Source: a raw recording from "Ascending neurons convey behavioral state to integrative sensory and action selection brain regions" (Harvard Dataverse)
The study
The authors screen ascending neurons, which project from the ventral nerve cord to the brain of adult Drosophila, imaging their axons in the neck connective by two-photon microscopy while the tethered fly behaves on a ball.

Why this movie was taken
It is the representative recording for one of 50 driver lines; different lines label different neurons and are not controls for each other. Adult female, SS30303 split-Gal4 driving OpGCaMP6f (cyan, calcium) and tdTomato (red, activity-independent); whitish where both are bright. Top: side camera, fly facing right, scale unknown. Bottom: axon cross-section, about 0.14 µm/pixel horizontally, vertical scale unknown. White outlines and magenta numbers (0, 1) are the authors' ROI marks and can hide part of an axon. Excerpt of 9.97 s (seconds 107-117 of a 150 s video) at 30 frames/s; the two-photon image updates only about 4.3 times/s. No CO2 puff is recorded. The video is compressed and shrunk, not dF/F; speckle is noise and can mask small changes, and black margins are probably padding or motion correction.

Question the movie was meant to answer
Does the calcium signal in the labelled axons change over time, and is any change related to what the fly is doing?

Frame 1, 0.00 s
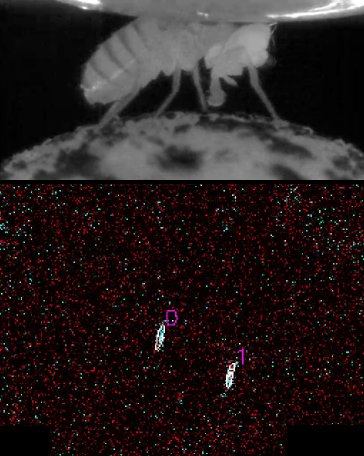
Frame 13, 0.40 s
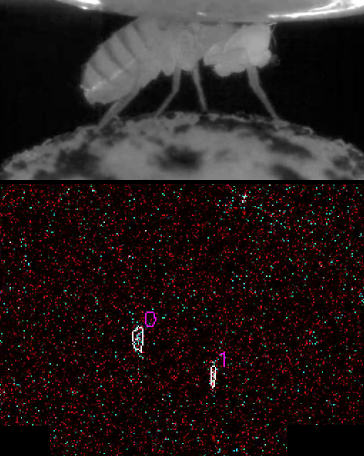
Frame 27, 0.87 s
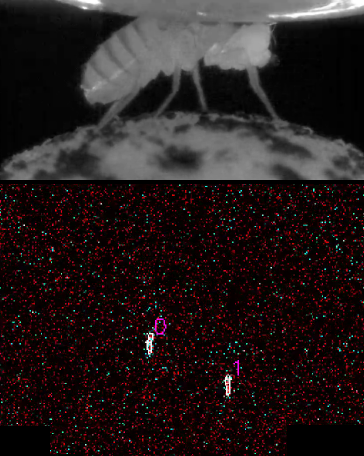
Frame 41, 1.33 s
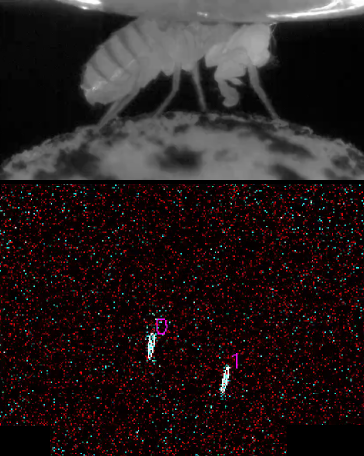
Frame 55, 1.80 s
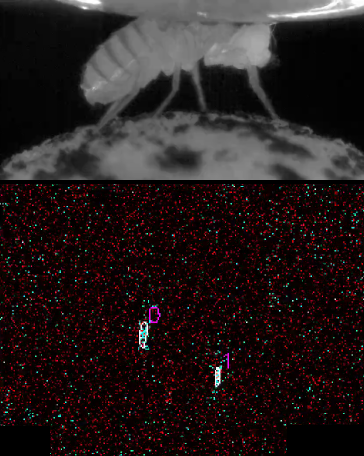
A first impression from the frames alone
Axon calcium builds over a train of proboscis extensions and outlasts each one. Seen: OpGCaMP6f in axon 0 is sparse in the first two seconds. It then fills the profile more with successive extensions: about a fifth above the start in the third cycle, roughly 40% by the sixth and 45-50% in the seventh, as estimated in the notes. It stays high in folded phases (e.g. 4.13 and 6.24 s) and is low after extensions stop, while tdTomato inside the profile is roughly unchanged. Inference: the neuron may carry a running measure of recent proboscis extension to the brain rather than a copy of each movement. A neuron whose cell body lies in the nerve cord would then be tracking a brain-driven action. Summed indicator decay, or a tonic feeding-like state that also drives the extensions, could give the same trace. This is one train in one fly.

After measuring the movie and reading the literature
Neck axon signal grows during repeated proboscis extensions
In one train of seven proboscis extensions in one tethered fly, calcium rose clearly in one of two labelled fibres running to the brain and weakly in the other, then fell after the train; the authors already reported this for an overlapping class of neuron.

What could not be tested comes first. This is one train of extensions in one fly; no other movie is of this line or shows a comparable resting train. The seconds before the clip, isolated extensions and manipulations are missing, so cause and mechanism are inferred.

What is seen agrees with the first reader. The fly stands still and extends its proboscis about every 1.1 s, seven times in view, then starts to walk. Green calcium signal in axon 0 ramps over the train: in a measure where the burned-in outline cancels, cycles run 5.0, 7.9, 11.8, 11.6, 14.6, 17.4, 15.0. It rises in 4 of 6 steps, and 10 of 10 late updates exceed the early maximum. It is as high with the proboscis folded as extended, and is back at its starting level about 1.2 s after the last extension. Axon 1 is weaker: 5 of 10 late updates exceed its early maximum and its interior green has no significant trend. The clear case is thus 1 of 2 axons.

Artefacts were checked. The red marker inside the profile is flat, the green/red ratio rises 31%, and none of 230 background patches rises nearly as much. Against this, total red with the outline included, and profile area, also rise in axon 0; controlling for them leaves the trend. The clip was chosen because fluorescence changed, and a looser measure rises in all 4 other lines too, so selection could supply a rise that happens to accompany extensions.

Meaning is less certain. A running count predicts axon 0 best when each cycle is left out in turn (R2 0.75, against 0.53 for a train state and 0.48 for a smoothed copy), but axon 1 prefers the smoothed copy, and a count restricted to extension times does poorly in both. If no extensions preceded the clip, summed indicator decay explains much of the ramp; if the train was already running, it does not. The end of the train coincides with walking.

The source paper, which I opened, already reports the phenomenon. It names SS30303 as overlapping SS31232, whose neurons ramp slowly over extension trains, plateau by the seventh extension, and are best predicted by integration over more than 10 s, in 25 trains from eight animals. The reader's inference, a running measure sent to the brain by nerve-cord neurons, is the paper's own. That this ramp is the published one is my inference from line overlap and shape. Nothing is left as new beyond another example.

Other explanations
1. Summed indicator decay from equal responses, about 0.25 as whole cause. If no extensions preceded the clip, half-life 0.8 s leaves no significant residual trend in axon 0 (rho 0.20, p=0.27) though cycle 6 is underpredicted by 3.6; if the train was already running, it leaves rho 0.78. It predicts axon 1 best out of sample. Earlier history unseen.
2. A tonic rest or feeding-like state that also drives extensions, about 0.3, overlapping with the best explanation. A state starting at 0 s predicts 0.53 and 0.44; a state already on predicts 0.24 and 0.35, so it would have to build gradually. Not separable from counting here.
3. Focus, motion or display, about 0.05. Box red and profile area rise with green in axon 0, which favours it somewhat; against it, non-white and interior red are flat, the ratio rises, and controlling for area, white pixels, box red and position leaves the time effect. After 7 s the profile shrinks as the fly walks, so the fall is less secure than the rise.
4. Excerpt selection: the window was picked from the fluorescence traces (metadata), and a looser profile measure also rises in 4 of 4 other lines without such trains (rho 0.68-0.89). Selection can produce a rise coinciding with PEs by chance; a rise alone is weak evidence of PE coding.
5. Walking-related suppression: the fall begins near ball movement (6.7 s) and the end of the train; cannot be separated.

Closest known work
PMC10076225 (opened): same phenomenon and preparation, overlapping line; differs in driver (SS30303 rather than SS31232) and in being one train. What is left as new: nothing beyond one further example. PMC6197219 (not opened, abstract opening): ascending neurons imaged in behaving flies; not proboscis. PMC5315463 and PMC7316511 (not opened): proboscis motor control and motor neurons; no ascending integration in the openings.

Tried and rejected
Largest-white-component outline detection failed, sometimes missing an axon, and was replaced by locating axons from the magenta labels. Interior means are unreliable alone because of outline and clipping, so the outline-cancelling difference, fixed-box ratio and non-white pixels were added. Position, red halo, outline area and background patches did not explain the rise. Half-lives above 0.95 s did not improve the PE model without earlier extensions. The other movies show occasional proboscis movement with walking or grooming (for example SS42740 late, R85A11) but no resting train in sampled frames; neither replicates nor negative controls. The profile measure rising in all four is a caution, not a control passed.

